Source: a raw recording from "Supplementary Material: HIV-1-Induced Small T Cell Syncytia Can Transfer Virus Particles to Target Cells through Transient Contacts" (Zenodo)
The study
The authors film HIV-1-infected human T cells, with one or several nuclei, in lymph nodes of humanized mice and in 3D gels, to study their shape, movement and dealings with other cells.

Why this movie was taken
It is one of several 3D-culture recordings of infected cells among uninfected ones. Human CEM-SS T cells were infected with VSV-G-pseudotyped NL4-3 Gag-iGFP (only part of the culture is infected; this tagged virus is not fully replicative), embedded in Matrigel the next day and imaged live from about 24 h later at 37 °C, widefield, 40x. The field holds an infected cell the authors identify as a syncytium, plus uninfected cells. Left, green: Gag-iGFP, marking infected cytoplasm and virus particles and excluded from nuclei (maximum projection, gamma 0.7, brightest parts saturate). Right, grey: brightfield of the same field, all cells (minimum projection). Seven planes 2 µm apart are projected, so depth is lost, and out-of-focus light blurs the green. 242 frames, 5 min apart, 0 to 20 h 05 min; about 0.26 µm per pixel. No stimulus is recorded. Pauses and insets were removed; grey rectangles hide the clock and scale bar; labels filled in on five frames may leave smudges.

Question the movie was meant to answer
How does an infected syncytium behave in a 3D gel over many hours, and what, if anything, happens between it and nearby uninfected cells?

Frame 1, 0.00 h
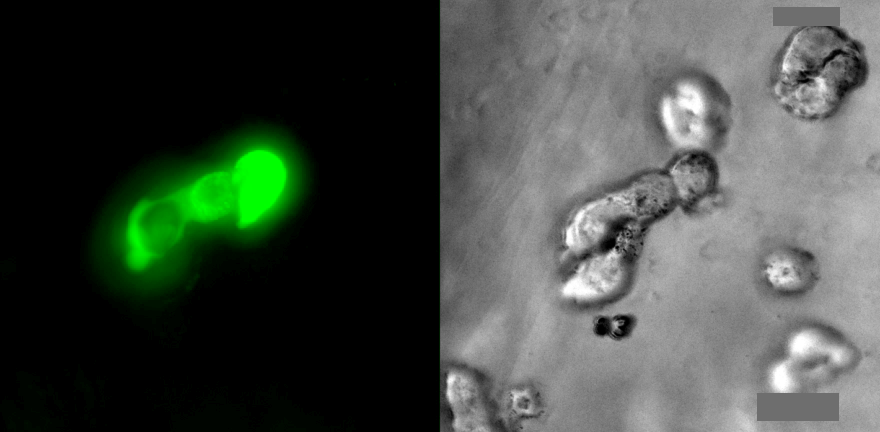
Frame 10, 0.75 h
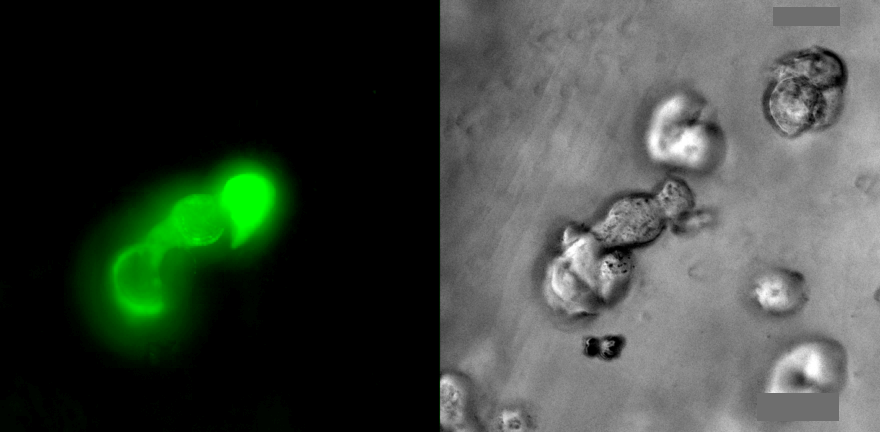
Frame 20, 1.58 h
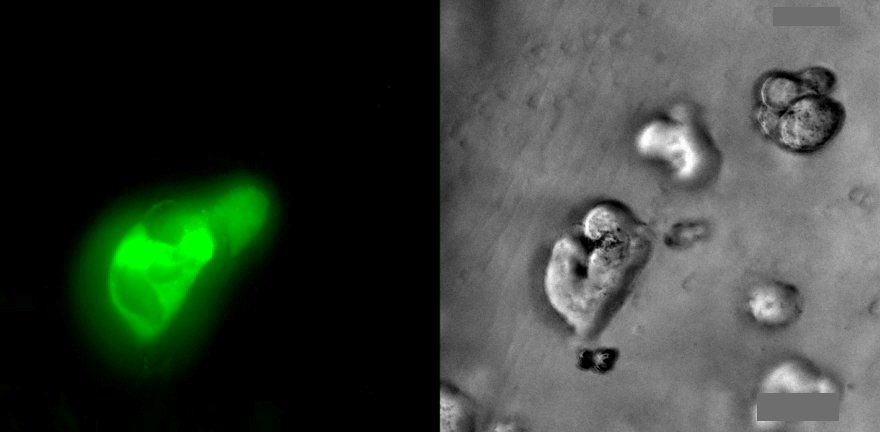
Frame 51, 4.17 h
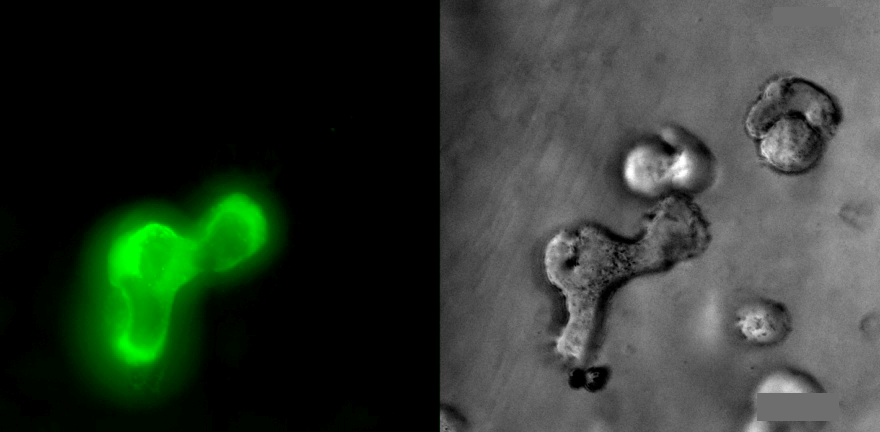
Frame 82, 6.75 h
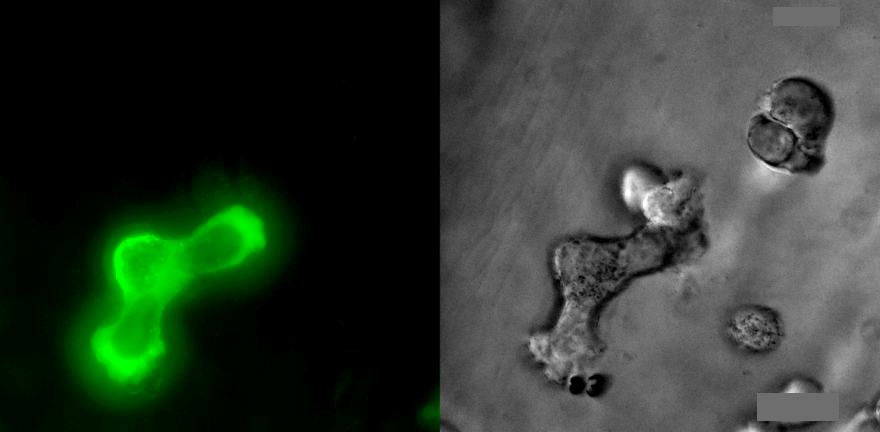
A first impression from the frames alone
An uninfected neighbour probably fuses: its Gag-poor interior fills within about 10 min and its border disappears. Seen: at 1.58-1.67 h the neighbour is a round, Gag-poor dome with a punctate rim beside a saturated band. By 2.25 h a round, punctate area of intermediate Gag lies beside a brighter half, and by 2.83 h one nearly even granular lobe is present. The earlier notes place the filling at 1.92-2.08 h. Known: an Env-opened fusion pore lets cytoplasmic Gag enter a target cell. Inference: the intermediate level followed by equalisation looks like mixing after a pore opens. Sliding of infected cytoplasm over the cell is the main alternative, because depth is projected.

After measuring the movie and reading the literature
Uninfected T cell apparently joins an HIV-infected syncytium
One uninfected T cell lying against an HIV-infected multinucleate cell lost its outline, took on the infected cell's glow and was not seen to leave, which fits the fusion stated in the authors' own caption, although a later cell that merely passed under or over the same body showed a similar brief rise in glow.

HIV-infected T cells carry Env and can fuse with uninfected neighbours, whose cytoplasm then mixes with theirs (established knowledge). The first reader proposed such a fusion about two hours into this movie.

What needs saying first is what could not be tested. The movie is a projection without z-planes, a target dye or an Env control. And the Gag rise, taken alone, fails a control in the same movie: a later uninfected cell that moved under or over the infected body rose to 1.01 of body level at frames 171-172 and then appears to come out on the other side at 0.09-0.22. The neighbour itself read 0.67 at frame 14 through overlap. Projection can therefore produce the apparent filling.

The observation is nevertheless there, in one of one neighbour. In frames 20-24 it is a round, Gag-poor cell with a punctate rim. Its linearised interior reads 0.45-0.56, then 0.68 at frame 25 and 0.65-0.72 to frame 33, with no overlap between the placement ranges for frames 24 and 25. Relative to the adjacent lobe it goes from 0.59 to 0.99 in one step, 1.92-2.00 h. By eye, its border is partly visible at frame 25 and gone by frames 28-31; a simple brightfield contrast measure showed no clear change. Donor loss is ambiguous: the surroundings lose about as much as the cell gains, but saturation changes at the same time.

What favours fusion is the aftermath. The passing cell was hidden for about 15-20 minutes; this neighbour was not seen to leave in frames sampled over about nine hours. The nearby upper pair was already two-lobed before the event, so it does not account for the neighbour. Three dim nuclear areas can be made out by about frames 52-60, although no clear dark nucleus is seen in the filled cell just after the event.

The source decides novelty. The deposited caption for this movie says that the syncytium initially has two nuclei, soon fuses with an uninfected cell and then has three, and the paper's Figure 3A caption calls it a syncytium with three nuclei. The plots there concern virus transfer. The nearest other opened paper measures T cell fusion in bulk.

Verdict: observation confirmed for one event; fusion about 87% likely, leaning on persistence and the authors' caption rather than on the brightness step. The pore and the moment of mixing are untested. Nothing new is left except an uncertain timing.

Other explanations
1) Sliding or overlap with an intact neighbour, about 10%. For: depth is projected, and this happened later in the movie, with a ratio of 1.01 at frames 171-172 before the cell came out unfilled; frame 14 as well. Against: here the rise persists, the border goes and no cell is seen leaving to frame 136. A mixed version, true fusion but with the one-frame step partly due to overlap, is also open. 2) Haze or refocusing, about 1%: lobes shift between frames 24 and 25, but the change is held for 8 or more frames. 3) Engulfment, about 1%: no dark inclusion remains. 4) Own Gag synthesis, <1%: the paper describes that as a much more gradual increase.

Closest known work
PMC4690882 (opened; record): nearest; same movie, same fusion stated in the caption. Left as new: only the apparent timing, which the overlap control weakens. PMC6950393 (opened passages): infected-uninfected T cell fusion measured by bulk luciferase assays and restrained by EWI-2; not live filling of one cell. PMC5823155 (opened, a check, short text without match; abstract): HIV Env-dependent lymphocyte fusion quantified. PMC6334456 (not opened, abstract): live Gag and Env trafficking at T cell synapses.

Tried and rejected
My first draft said later contacting cells stay dim inside and that the Gag measure separates filling from contact. Withdrawn: it stopped at frame 168, and the same cell rose to body level at 171-172 before re-emerging dim. Donor loss was tested by whole-field sum, body median and inside/outside sums: ambiguous because of saturation, so not used. Disc readings at frames 14-19 vary from 0.32 to 0.67 as the neighbour moves under or over the body, so they were not used as baseline. That the missing neighbour became one of the upper pair was checked and is not favoured: the pair was two-lobed before. Brightfield SD gave no clear change at the event; border loss is therefore by eye.

